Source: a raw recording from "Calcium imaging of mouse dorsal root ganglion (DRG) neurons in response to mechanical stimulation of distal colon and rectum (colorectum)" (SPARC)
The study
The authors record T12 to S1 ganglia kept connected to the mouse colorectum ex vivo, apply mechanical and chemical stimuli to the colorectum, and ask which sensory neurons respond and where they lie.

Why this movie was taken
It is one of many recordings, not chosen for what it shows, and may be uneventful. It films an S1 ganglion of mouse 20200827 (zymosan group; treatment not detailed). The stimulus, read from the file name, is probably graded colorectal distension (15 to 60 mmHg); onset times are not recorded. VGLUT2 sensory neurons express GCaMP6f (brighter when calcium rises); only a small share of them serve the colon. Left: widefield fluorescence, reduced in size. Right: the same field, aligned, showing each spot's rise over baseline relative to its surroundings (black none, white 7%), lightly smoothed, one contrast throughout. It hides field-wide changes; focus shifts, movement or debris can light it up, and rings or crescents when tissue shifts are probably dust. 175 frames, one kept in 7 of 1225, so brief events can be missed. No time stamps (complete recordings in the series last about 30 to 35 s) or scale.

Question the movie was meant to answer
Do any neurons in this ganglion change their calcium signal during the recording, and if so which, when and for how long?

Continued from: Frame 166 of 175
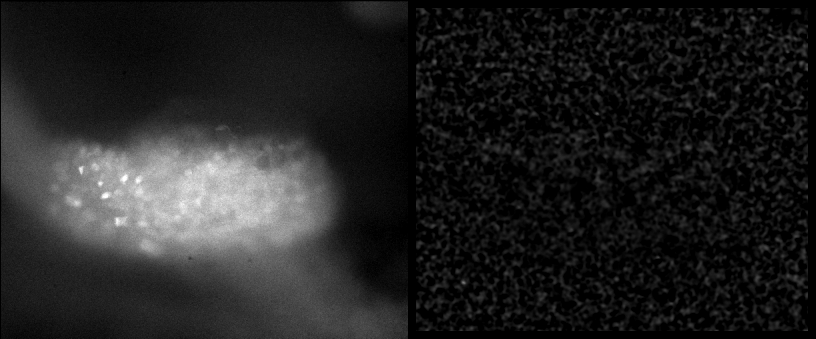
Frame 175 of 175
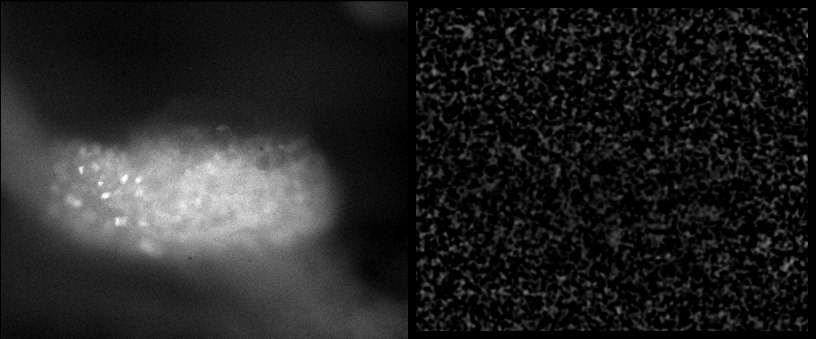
The ganglion ends nearly silent, with one small neuron clearly active. It is the upper-edge soma toward the far end, the one that was brightest at the very start and flickered many times since. It rises over about 0.8 s to roughly 7%, dips, partly recovers and is still raised in the raw fluorescence at the last frame, where higher background noise buries it in the map. Spikes renewed at least once could produce this. The tissue is at rest, so this firing does not need a stretch. The neuron nearer the lower edge keeps a weak remnant. The late diffuse patches at and beyond the far margin are not neuronal responses.

Across the recording about a dozen neurons fired in staggered bouts, many about a second long and several lasting a few seconds, and most fired more than once. Some of this looks like intermittent discharge. But the ganglion also shifted in plateaus of about 5 s, the last beginning near frame 106, as stepped distension would make it, and the strongest bout, the longest mid-ganglion bouts and the lower-edge pulses began soon after a shift. Without recorded pressure or a label from the colon, none can be called a colorectal afferent for certain.

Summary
This S1 ganglion holds sensory somata whose GCaMP6f brightens when invading spikes admit calcium and fades over 1 to 2 s as it is cleared. Times assume about 0.2 s per kept frame. About a dozen neurons fired, most more than once. Three rises present at the start faded; two of those somata fired again in alternating bouts (frames 12 to 40). One mid-ganglion neuron was raised at the start, from 43 to 66, and again from 88 to about 118. After a lull near frame 70 several neurons fired short bouts. The strongest neuron fired briefly near 65, then rose steadily from 106, sagged, peaked at 132 and was nearly clear by 144, with a neighbour joining. The end was almost silent apart from an upper-edge neuron still active at the last frame. Most somata never visibly changed.

The ganglion also shifted in four plateaus, about frames 8 to 32, 40 to 65, 73 to 98 and 106 to 130, the first two faint. Two other S1 distension recordings, one from another mouse, shift at the same times, and a shear recording does not. Plateaus of about 5 s match this group's published steps of 15, 30, 45 and 60 mmHg (PMC6513768), so they very probably mark the distension.

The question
Yes, some neurons change calcium. The best case is the strong mid-ganglion neuron: about 14% above baseline, roughly 7 s (frames 106 to 144), in both the map and the raw fluorescence. The two early neurons and the mid-ganglion bouts are also convincing; many other events last about a second. Spots that rise only with the tissue, especially at 106 to 130, are less secure. Inferred steps make the strong neuron a candidate high-threshold afferent: it climbs through the last step, far more slowly than the tissue moves, and outlasts it. The mid-ganglion neuron followed the second and third steps but was also up before the first. Across the cells checked, locking to the steps was weak, and several fired in the gaps or after the last step, so ongoing discharge is also present. None is proven to serve the colorectum.

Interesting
1. The lower-edge neuron brightened within about 0.4 s of each of the last three shifts and dimmed while the tissue stayed displaced. It may be a rapidly adapting afferent, or be jolted by the tug itself. Recording pressure, and repeating it with the nerve slackened or the colon disconnected, would separate these.

2. Neighbouring mid-ganglion neurons lit in sequence or overlapped (frames 46 to 67, 116 to 135). Coupling of neurons and satellite glia, increased in inflamed ganglia (PMC4602093), could contribute, but shared stretch or chance is as likely. Compare neighbour correlations with shuffled data, without zymosan, and with a gap-junction blocker such as carbenoxolone, which has other effects.

3. The brightest somata at one end barely changed, although a few spots beside them did. They may have high expression, calcium overload or damage, or receive no input; several are saturated in the fluorescence shown, which could hide responses. Nerve stimulation or high potassium at lower exposure would test whether they can respond; a viability dye would test damage.

